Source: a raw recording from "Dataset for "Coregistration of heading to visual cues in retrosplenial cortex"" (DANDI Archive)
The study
The authors image calcium activity in posterior dysgranular retrosplenial cortex of awake, head-fixed mice in a round, air-floated chamber with wall cues, and ask how this cortex relates the sense of heading to visual landmarks. They image local excitatory neurons or incoming axons from thalamus or higher visual areas.

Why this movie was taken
It is one of many recordings, not selected for its content, made to sample activity of axons from higher visual areas AM/PM. Male wild-type mouse SKKS097 had AAV-Syn-GCaMP6s injected there; brightening reports calcium rises, and stray labelled cell bodies or dendrites may show. A motor turns wall and floor around the mouse; the wall pattern (stars and bars) repeats every 180 degrees. This is the first rotation block, with lighting not specified. Heading starts at 309 degrees; full turns end at 19.2, 38.6 and 57.6 s. Cue positions are unknown. Left: fluorescence. Right: dF/F against each pixel's 25th percentile in this clip, -23.4% (black) to +136.9% (white), lightly smoothed. 150 frames, 0.4 s apart, each averaging 4 raw frames; 0 to 59.6 s assuming 10 frames/s (the file states about 20). Pixels 1.82 µm. Sideways motion was corrected; focus shifts remain, and bleaching was not corrected.

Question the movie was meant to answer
Does axonal fluorescence change as the chamber turns, where and when, and does any change recur at particular headings?

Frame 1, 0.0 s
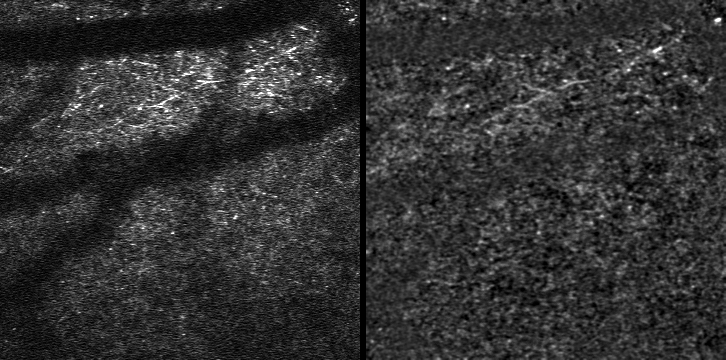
Axons from higher visual areas AM and PM run through posterior dysgranular retrosplenial cortex here, carrying processed visual signals into a region that relates landmarks to the animal's sense of heading. Each axon is a thin cable studded with boutons. Spikes open voltage-gated calcium channels, the calcium triggers transmitter release, and GCaMP6s bound to that calcium brightens, decaying over about a second or more, so closely spaced spikes merge into one signal. As the motor turns the chamber, landmarks sweep past a stationary head, so a landmark-driven axon should brighten at particular headings, perhaps twice per turn because the pattern repeats every 180 degrees.

Labelled fibres and puncta, probably boutons, are densest in the tissue between two broad dark bands, most likely surface blood vessels that absorb and shadow the light; the sparser signal beyond the lower vessel may reflect fewer axons or poorer optical access.

At the outset, activity looks sparse. A thin, branching process in the bright patch and a short segment near the upper vessel stand above their own baselines, so they probably hold raised calcium, although a small focus difference could contribute. Their continuous, branched form fits axons, but a stray local dendrite remains possible. Elsewhere, isolated specks cannot be told from noise, and one frame cannot show heading tuning.

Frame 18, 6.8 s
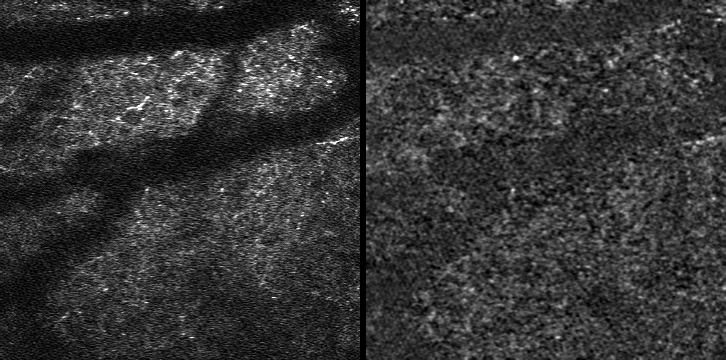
The branching process that opened the clip loses much of its contrast by 1.2 s and most of the rest by about 2.4 s, a pace that fits GCaMP6s unbinding calcium after a burst. Other fine fibres change over these seconds too, so a drift of the imaging plane in depth may contribute; the earlier note gave focus too small a role.

The same caution applies to a beaded segment just below the lower vessel. It appears by 2.4 s and is still there at 6.8 s, longer than one isolated GCaMP6s transient would usually last. Either this axon keeps firing, renewing calcium in its boutons, or it has come into focus. A short branched process in the bright patch also roughly triples its contrast between 3.2 and 4.0 s and stays bright to 6.8 s, so it too may be firing repeatedly; its weak dF/F says only that this brightness is not rare for it. A short piece in the upper part of the patch behaves more like a single burst, peaking at 4.8 s and mostly gone by 6.8 s.

The chamber has turned about 128 degrees, less than one 180-degree repeat of the wall pattern, so recurrence cannot be tested yet. No synchronous wave of axonal activity accompanies the turning.

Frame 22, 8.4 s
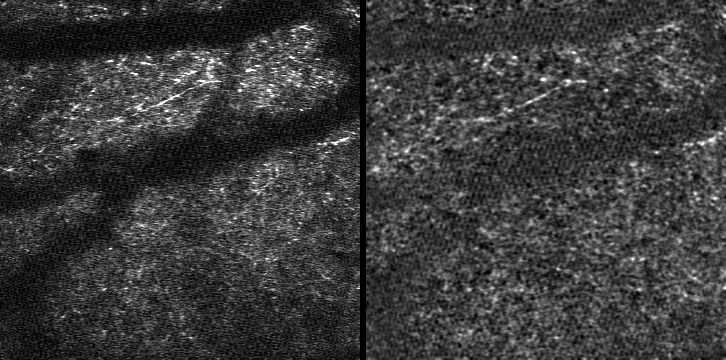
A long, thin process now stands out across the bright patch between the vessels, probably because its axon has fired, although entry into the imaging plane could contribute. It gains contrast from 7.6 to 8.4 s, along most of its length and well above its own baseline. A burst could do this, since spikes travel such a distance within milliseconds and GCaMP6s would brighten all along it at once. Its course matches that of the opening process at 0.0 s, so this is probably the same axon lighting up again.

Over the same 0.8 s the short branched process beside it loses about a third of its contrast. That could be a depth shift or calcium clearing in a second axon. The narrow vessel shadow crossing the patch, which calcium does not affect, keeps its usual depth, so it gives no sign of a focus change. The beaded segment below the lower vessel stays bright throughout.

The chamber has turned about 159 degrees, still short of one pattern repeat. If this process was active, it should decay over a second or so, whatever its neighbours do.

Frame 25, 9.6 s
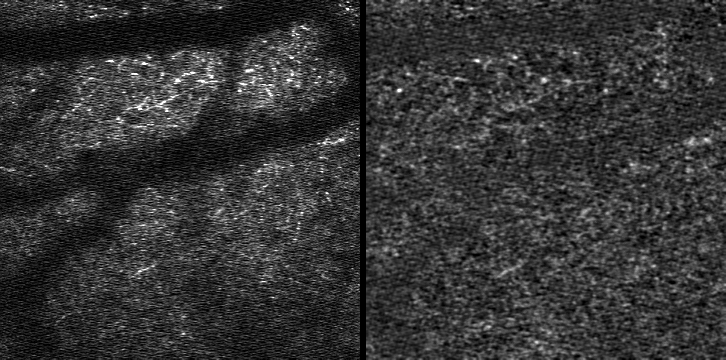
The long process across the bright patch is losing its signal, as expected if firing has stopped and GCaMP6s is giving up calcium. It peaks near 8.8 s, is patchier by 9.2 s and is faint in dF/F at 9.6 s, though roughly two thirds of its peak contrast remains. Branched fibres beside it regain some contrast meanwhile, so a small focus change could add to the loss, but the narrow vessel shadow shows no steady change. The beaded segment below the lower vessel stays bright in fluorescence, although its dF/F looks shorter.

In the sparser tissue farther below, a short straight process appears at 9.2 s and persists at 9.6 s, either an axon starting to fire or one entering focus.

The chamber has now turned a little over 180 degrees, so the wall pattern should match the opening view. The fading long process follows the same course as the process that was fading at 0.0 s, and is about as bright. This is the first sign that one axon responds once per pattern repeat, but a single repeat cannot exclude a coincidence of focus.

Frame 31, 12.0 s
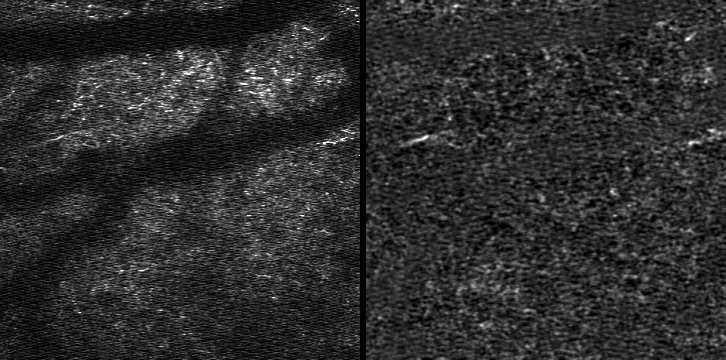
A thin process at the far end of the bright patch, just above the lower vessel, has either begun sustained firing or drifted into the imaging plane. A trace is present at 10.4 s and it has nearly reached its full brightness by 10.8 s, then holds and stands strongly above its own baseline at 12.0 s. An axonal burst could produce that quick onset, and repeated spikes the plateau. The branched fibres within the patch lose a little contrast over the same seconds, so a slow depth shift remains possible.

The long process goes on fading and is lost by 12.0 s, about 3 s after its peak, a course suited to calcium clearing. The beaded segment below the lower vessel stays bright, slightly more so from 10.4 s, while a short piece near the upper vessel appears by 11.2 s. The short straight process in the sparser tissue weakens in dF/F from 10.0 s, so it gives little evidence of sustained firing.

The chamber has turned about 226 degrees. The beaded segment was also bright at the matching pattern position, near 2.4 s, but it has stayed bright almost throughout the interval, which does not point to one preferred heading.

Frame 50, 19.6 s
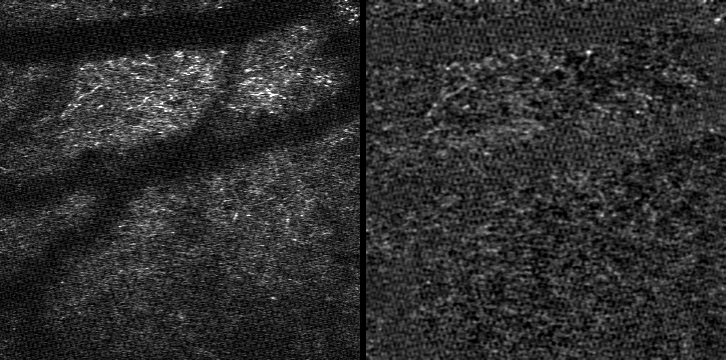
The long process in the patch lights up again at 18.0 s, about half a turn after 8.4 s, so its axon probably fires once for each repeat of the wall pattern. It begins to rise at 17.6 s, forms a thin line at 18.0 s and is weak from 18.4 s. The rise is smaller and briefer than the one at 8.4 s, so a momentary focus shift could still contribute, though the narrow vessel shadow holds its depth.

Meanwhile the two segments flanking the lower vessel decline, either because their firing ends or because they leave the imaging plane. The process just above the vessel weakens after 14.4 s and is near its baseline by about 17 s. That is several seconds of raised signal, longer than one brief GCaMP6s transient. The beaded segment below the vessel fades more slowly, with a short piece still visible at 18.4 s.

The branched fibres in the patch brighten from about 13.6 to 15.6 s, roughly half a turn after 4.0 to 7.6 s, so they too may follow the pattern, at a different phase from the long process. By 19.6 s a fine process along the patch's margin rises while fibres in the sparser tissue fade, as a tilting plane or different axons might. The chamber has just completed one turn.

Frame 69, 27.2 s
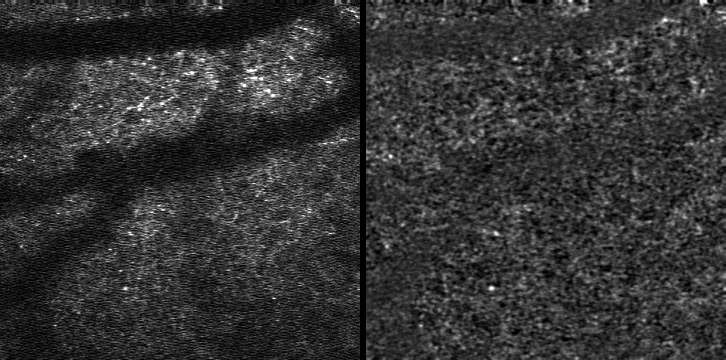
Several axon pieces brighten early in the second turn, some at headings where they brightened before. A short process beside the upper vessel rises above baseline from 20.8 to 22.0 s and is lost by 24.8 s, a time course compatible with a brief burst. A beaded segment just below the lower vessel also stands out at 22.0 to 23.2 s, within the predicted 20 to 24 s window, but only modestly above its own baseline. That is weak support for a repeat.

The branched fibres in the patch roughly double their contrast between 22.8 and 23.6 s and stay bright to 27.2 s, one full turn after 4.0 to 7.6 s and half a turn after 13.6 to 15.6 s. Axons firing with each pattern repeat would do this, and their small dF/F gain may simply mean they are often bright. A brain that moves in depth twice per turn could mimic it. A curved fibre in the sparser tissue is also crisp by 24.8 s.

The narrow vessel shadow keeps its depth to 27.2 s, so it gives no independent sign of movement here. The long process is only beginning to emerge at 27.2 s; its matching heading comes at about 27.7 s.

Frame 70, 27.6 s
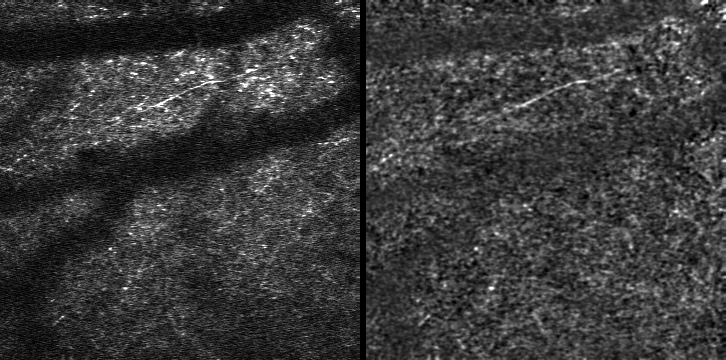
The long process across the bright patch has returned at the same chamber heading, one full turn after 8.4 s, as predicted. It is barely distinguishable at 27.2 s, then nearly continuous and well above its own baseline at 27.6 s. If this is an axon firing a burst, spikes would invade its whole visible length within milliseconds, and GCaMP6s would rise everywhere at once, as seen here.

Together with the weaker rise at 18.0 s, half a turn earlier, this makes a sequence spaced by one repeat of the wall pattern, which favours landmark-driven firing. It does not prove it. Between these two frames the narrow vessel shadow also fades, the tissue brightens, the cluster of puncta beside it changes, and short fibres emerge in the sparser tissue, so this time the imaging plane has probably moved in depth as well. The shadow did not fade at 8.4 or 18.0 s, so a depth shift alone explains the series poorly. The next tests come near 37 s and 47 s.

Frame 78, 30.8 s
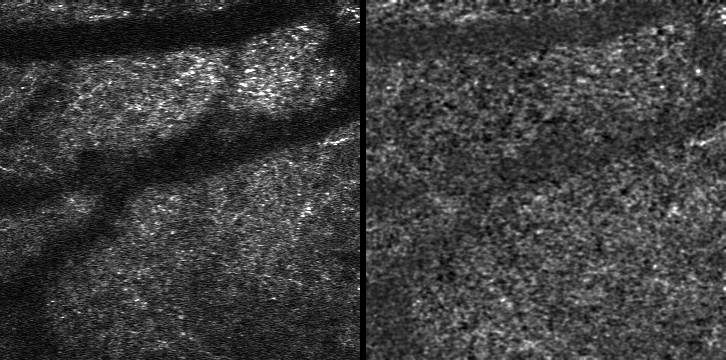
The long process is losing its signal along its whole length, as expected if an axonal burst has ended and GCaMP6s is releasing its calcium. It is strongest at 28.0 to 28.4 s, still clear but shorter at 28.8 s and faint in dF/F from 29.2 s. By 30.8 s its contrast is about half its peak and only traces remain. This is slower than its fade in the first turn, so either firing lasted longer or it stayed in focus longer. The narrow vessel shadow recovers part of its depth by 28.8 s, so tissue movement may add to the loss.

Meanwhile the segment just below the lower vessel rises above its baseline by 30.8 s, near the heading where it was bright at about 11 to 12 s. Beyond it, a small cluster of puncta, possibly boutons, strengthens from 29.6 s and persists. The process above the lower vessel, bright at 12.0 s, has no clear counterpart, so not every signal recurs. Local firing remains possible for these, alongside focus change.

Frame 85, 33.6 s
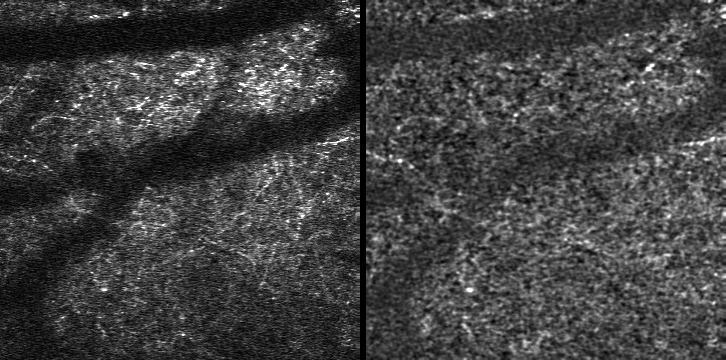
Two separate axon segments hold raised signal as the chamber reaches about 266 degrees into its second turn, suggesting repeated firing or a longer stay in focus. The beaded segment just below the lower vessel remains above baseline from 30.8 to 33.6 s, too long for one brief GCaMP6s transient. At the patch's opposite end, just above that vessel, a thin process emerges in pieces by 32.0 s and is a beaded line at 33.2 to 33.6 s. It lies farther along the vessel than the process bright at 12.0 to 14.4 s and slopes the other way, so a different axon is probably involved; the earlier process still has no counterpart.

The punctate cluster in the sparser tissue fades gradually from 32.0 s, as expected if boutons clear calcium after firing. Many fibres sharpen at 33.6 s, and the branched fibres of the patch brighten again, as they did near 14.4 s at this heading and near 24 to 25 s half a turn earlier. That timing fits axons following the repeating wall pattern, but depth movement that recurs with rotation remains an alternative.

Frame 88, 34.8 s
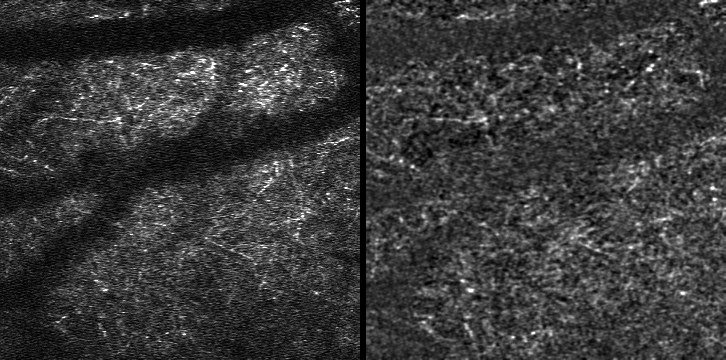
A thin process in the bright patch now rises above its own baseline, either because an axon has fired or because the tissue has shifted and carried it into the imaging plane. It is indistinct at 34.0 s, stands out by 34.4 s and forms a more continuous line at 34.8 s. That rapid onset along its length would suit an axonal burst, but the tissue just below it falls below baseline at the same time, and the branched fibres nearby change outline. Straight and branched fibres in the sparser tissue also sharpen together with only modest dF/F gains, so movement of the brain probably contributes much of the change.

Both segments flanking the lower vessel weaken from 34.0 s, as expected if firing ended or focus moved. The chamber is about 290 degrees into this turn, half a turn after 24.8 s, when sparse fibres were also crisp. This repeat could mimic a response to the wall pattern, so it does not establish tuning.

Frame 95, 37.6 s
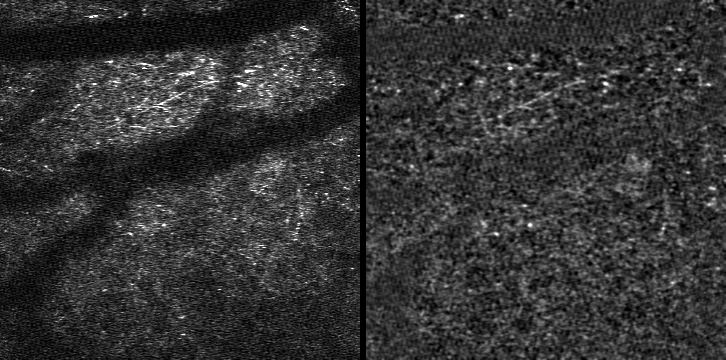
The long process in the bright patch brightens again, so its axon has probably fired another train half a turn after its last rise. A trace is present at 35.6 s and a clear line at 36.0 s; it stays well above baseline through 37.2 s and is dimming by 37.6 s, as GCaMP6s would if firing had slowed.

This is the return predicted for about 37 s, and it matches the weaker rise at 18.0 s one turn earlier. The process has now brightened at each half turn since the start, which supports a response to the pattern's 180-degree repeat. It began over 1 s early this time, about 25 degrees ahead of the heading at 18.0 s, so the lock to the pattern is not exact on this half of the turn.

Focus may still be moving: straight and branched fibres in the sparser tissue blur by 36.8 s, and the process that rose at 34.8 s fades over the following two seconds, although calcium clearing could do that too. The narrow vessel shadow dims only slightly, less than at 27.6 s. That further weakens the idea that one recurring depth shift explains all the rises.

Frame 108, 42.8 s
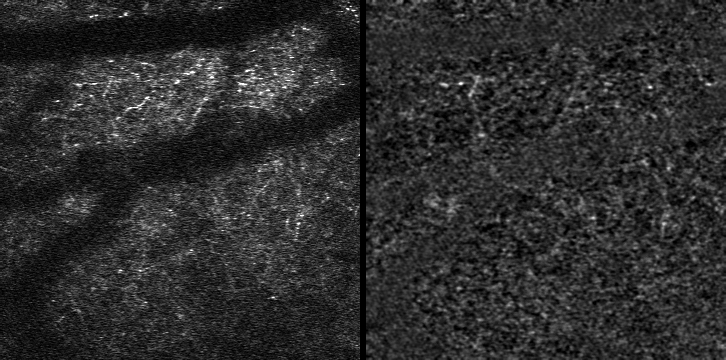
The axon behind the long process in the patch has probably stopped firing. Its signal breaks into pieces by 38.4 s and is mostly lost by 39.2 s, a pace suited to GCaMP6s giving up calcium. Focus could have hastened the loss, because the fibres around it change too. Pieces of a thin line along the patch's upper side are raised from about 38.0 to 40.4 s. A short fibre piece in the sparser tissue, present at 40.0 and 41.2 s and faint by 42.0 s, could be a brief burst or a passing focal shift.

The clearest new candidate is a short branched process near the upper side of the patch. It appears by 42.0 s and remains well above baseline at 42.8 s, so its axon may be firing. A winding fibre nearby also doubles its contrast from 41.6 to 42.4 s; its little dF/F gain may reflect how often it is bright. Branched fibres in the patch also brightened near 4, 14, 23 and 33 s, about every half turn. Either their axons follow the wall pattern or the brain moves with it; a decay of the new process while the winding fibre stays bright would favour firing.

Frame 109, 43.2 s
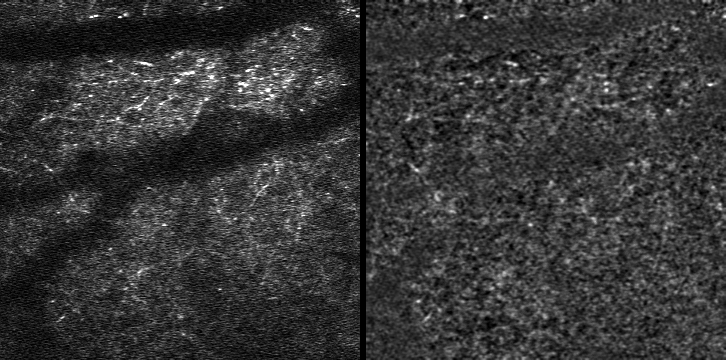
The imaging plane has probably shifted within the cortex, so the short branched process flagged at 42.8 s is a weaker candidate for axonal firing. It drops from well above baseline to undetectable in one 0.4 s step, whereas GCaMP6s usually takes a second or more to release its calcium after a burst.

The winding fibre stays visible, which on the earlier test would favour firing, but that test was too simple: fibres at slightly different depths can leave focus separately. Around it, more branches become clear. In the sparser tissue a straight beaded fibre fades while a branched one sharpens, with little dF/F gain, an exchange that depth movement could produce.

A short piece beside the upper vessel rises above baseline, and could be firing or newly in focus. The chamber is nearly 90 degrees into its third turn, close to where branched fibres became bright after 4 s and 23 s, and half a turn from 14 and 33.6 s. That recurrence could come from brain movement linked to rotation or from axons following the wall pattern; this frame does not decide between them.

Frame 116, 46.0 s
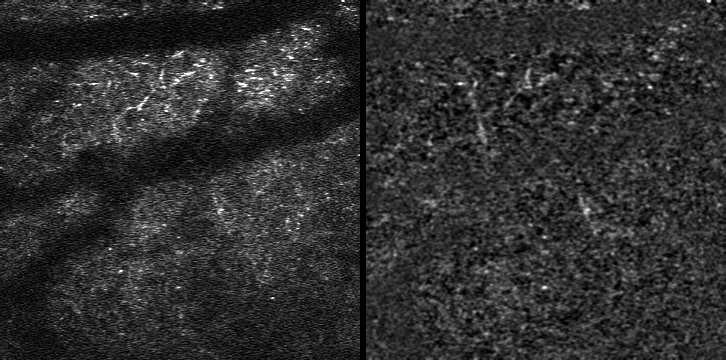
An axon at the patch's far end has probably fired again half a turn after its last rise. A horizontal process there rises above baseline at 43.6 to 44.0 s and is fading by 44.8 s. It follows the same course as the process that rose at 34.4 to 34.8 s, close to 180 degrees of rotation earlier, so the wall pattern may drive it, although a depth shift that repeats with rotation could mimic this. Branched fibres in the sparser tissue sharpen at 44.0 s and blur by 46.0 s.

One short piece in that sparser tissue behaves differently: it is clear by 45.2 s and stays above baseline to 46.0 s as its neighbours fade. Repeated spikes could keep calcium high in this axon, but it may simply lie at the depth now in focus.

In the patch, a process running down toward the lower vessel, only hinted at by 45.6 s, is clear by 46.0 s. It includes the short branched process seen at 42.0 to 42.8 s. Nearby branches sharpen and gain dF/F with it, so a focal shift probably contributes. The chamber is about 143 degrees into its third turn, roughly 1 s before the heading matching 8.4 and 27.6 s; this process takes a different path from the long one.

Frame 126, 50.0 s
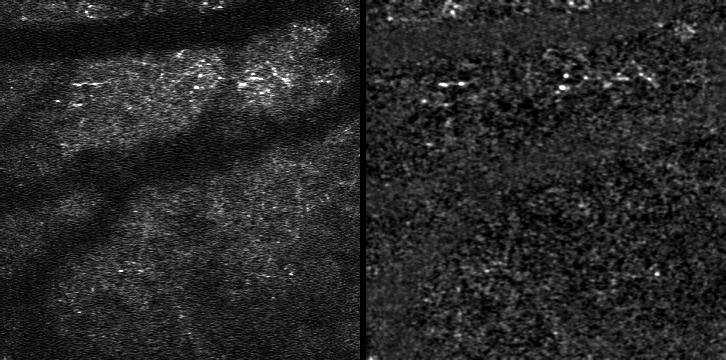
The long axon-like process in the patch brightens for a third time at about the same heading, 155 degrees into the turn, matching 8.4 and 27.6 s and meeting the prediction for about 47 s. It is emerging at 46.4 s, continuous at 46.8 s, strong to 48.0 s, in fragments by 48.8 s and lost by 50.0 s. That quick rise and slower fall suit a short spike train and GCaMP6s decay. The process seen at 46.0 s was a different one, as it follows another path and is replaced.

With the rises at 18.0 and 36.0 s between them, the axon has now brightened at every half turn, which favours a response to the repeating wall pattern. Focus is not excluded: the narrow vessel shadow fades somewhat as the axon appears and has deepened by 50.0 s, as in the second turn though not the first, while neighbouring fibres swap.

Short beaded pieces along the patch's upper side, possibly strings of boutons, stay above baseline from 48.0 to 50.0 s, when bright puncta join them. Sustained firing is possible, but surrounding tissue dims and its fine fibres vanish, so focus probably contributes. The short piece in the sparser tissue flickers until 49.2 s, then fades.

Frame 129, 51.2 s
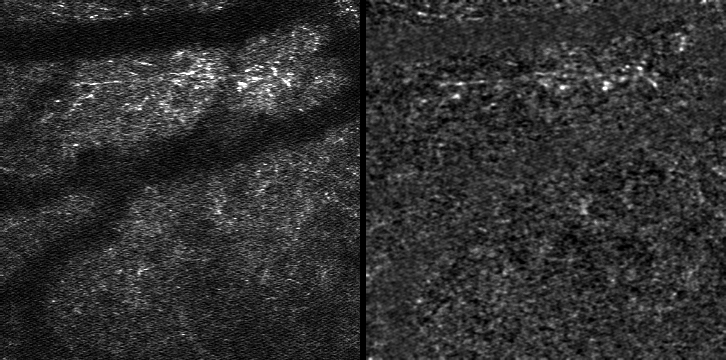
The row of axon pieces along the patch's upper side still holds raised signal, now more than 3 s after it appeared, so some of these axons may be firing repeatedly. But its members are changing, which suggests tissue movement. The two bright puncta, possibly boutons, last through 50.8 s; by 51.2 s one is lost and the other is dimmer, a pace that would suit calcium clearing. Over the same step, other puncta farther along the row strengthen, and the short bright segment at the row's opposite end becomes a longer, thinner, weaker line.

Meanwhile the surrounding tissue recovers from its dip below baseline, and many fine fibres in the patch sharpen with little dF/F gain, so the brain is probably moving back in depth. In the sparser tissue a bright punctum is lost by 50.8 s as a branched fragment becomes clearer.

The chamber is about 240 degrees into this turn. No comparable row stood out near 13 or 32 s, the matching headings. However, the segment at the row's far end was also raised from 38.0 to 40.4 s, at a pattern position that only loosely matches this one, so a pattern response is possible but poorly timed.

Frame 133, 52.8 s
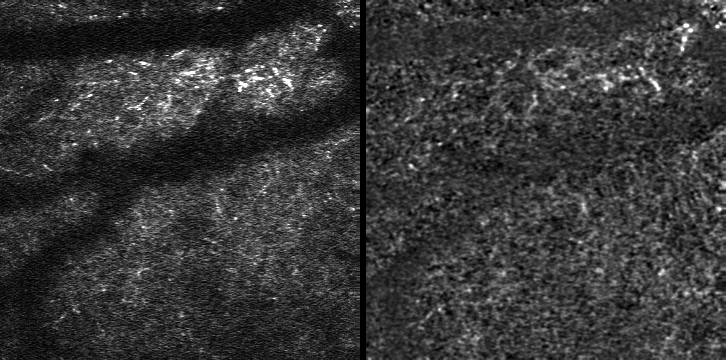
The imaging plane is probably still moving through the cortex, and the row of axon pieces along the patch's upper side breaks up as it does. At one end, the long thin segment holds through 51.6 s, is in fragments at 52.0 s and is lost by 52.4 s. That fading could be GCaMP6s releasing calcium, but branched fibres beside it sharpen over the same second with little dF/F gain, which may mean a change of depth.

At the row's other end, a short curved process persists and strengthens by 52.8 s, as a bead cluster near the upper vessel, possibly boutons, also rises. Renewed firing could do this, but tissue along the lower vessel's margin brightens too, hinting that the vessel's edge has shifted.

The chamber is about 272 degrees into this turn. Patch fibres also sharpened near 14.4 and 33.6 s, the matching headings, and near 5, 24 and 43 s at the opposite ones. Something therefore repeats with each half turn, either brain movement or axons following the wall pattern. The paired axon segments flanking the lower vessel at 33.6 s have no clear counterpart, which argues against tuning in those two.

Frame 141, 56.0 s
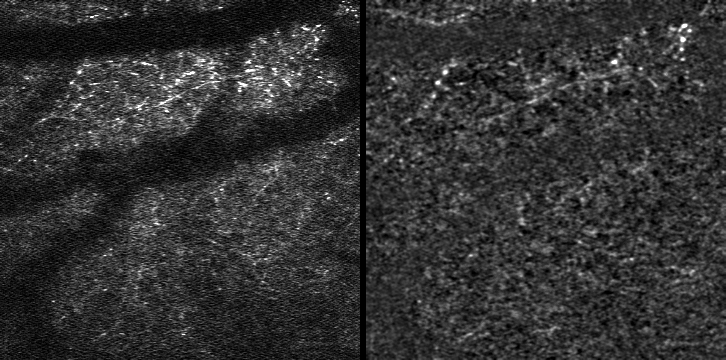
The long, thin process in the bright patch rises above its baseline at 56.0 s, so its axon has probably begun firing again. It is no more than a trace at 55.6 s, then can be followed along much of the patch, though only modestly bright. The chamber is about 333 degrees into this turn, close to the headings of the rises at 18.0 and 36.0 s and roughly half a turn after 46.8 s. That adds support for a response to the 180-degree wall pattern, with the narrow vessel shadow still visible as at 36 s. But a line beyond the upper vessel emerges in the same step and patch fibres sharpen, so depth movement still competes.

The short curved process fades gradually from 53.2 s, a pace suited to calcium clearing. The bead cluster near the upper vessel stays raised throughout, and a beaded row at the patch's far end builds from 54.4 s; sustained bouton activity or focus could explain either. The beaded segment just below the lower vessel is modestly raised from 53.6 to 56.0 s, somewhat later in the turn than at 30.8 to 33.6 s.

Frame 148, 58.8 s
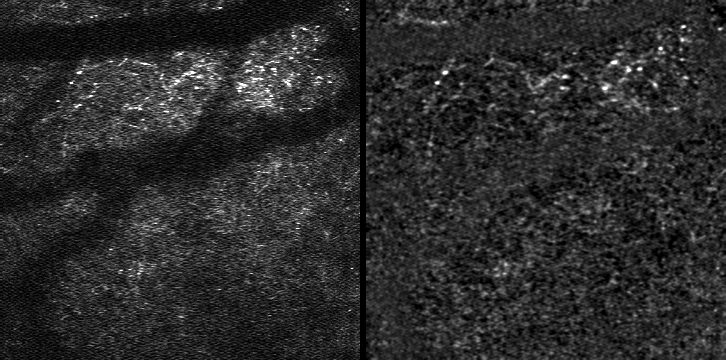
The long process in the patch has a shorter rise than in the earlier half turns, so its axon may have fired only briefly. It peaks at 56.4 s, is weak by 56.8 s and flickers back once at 57.6 s. The axon has still brightened at every half turn of the movie. However, GCaMP6s usually takes longer to release its calcium, and the quick loss and return, as patch fibres change outline, suggest that focus interrupts this rise.

A different set of axon pieces then rises. Puncta in the patch's far lobe, probably boutons, gather from 57.6 s and stay raised to 58.8 s, while a kinked, beaded process across the narrow vessel shadow becomes clear from 58.0 s. Repeated spiking could sustain both, but fibres in the sparser tissue blur meanwhile, so a depth shift is also possible.

The bead cluster near the upper vessel has stayed raised for about 6 s while heading changed by over 110 degrees, which argues against sharp heading tuning. The fourth turn has begun. No similar bouton cluster stood out near 20 or 40 s at the matching headings, and the puncta raised in this lobe around 0 to 1 s match the present ones only weakly.

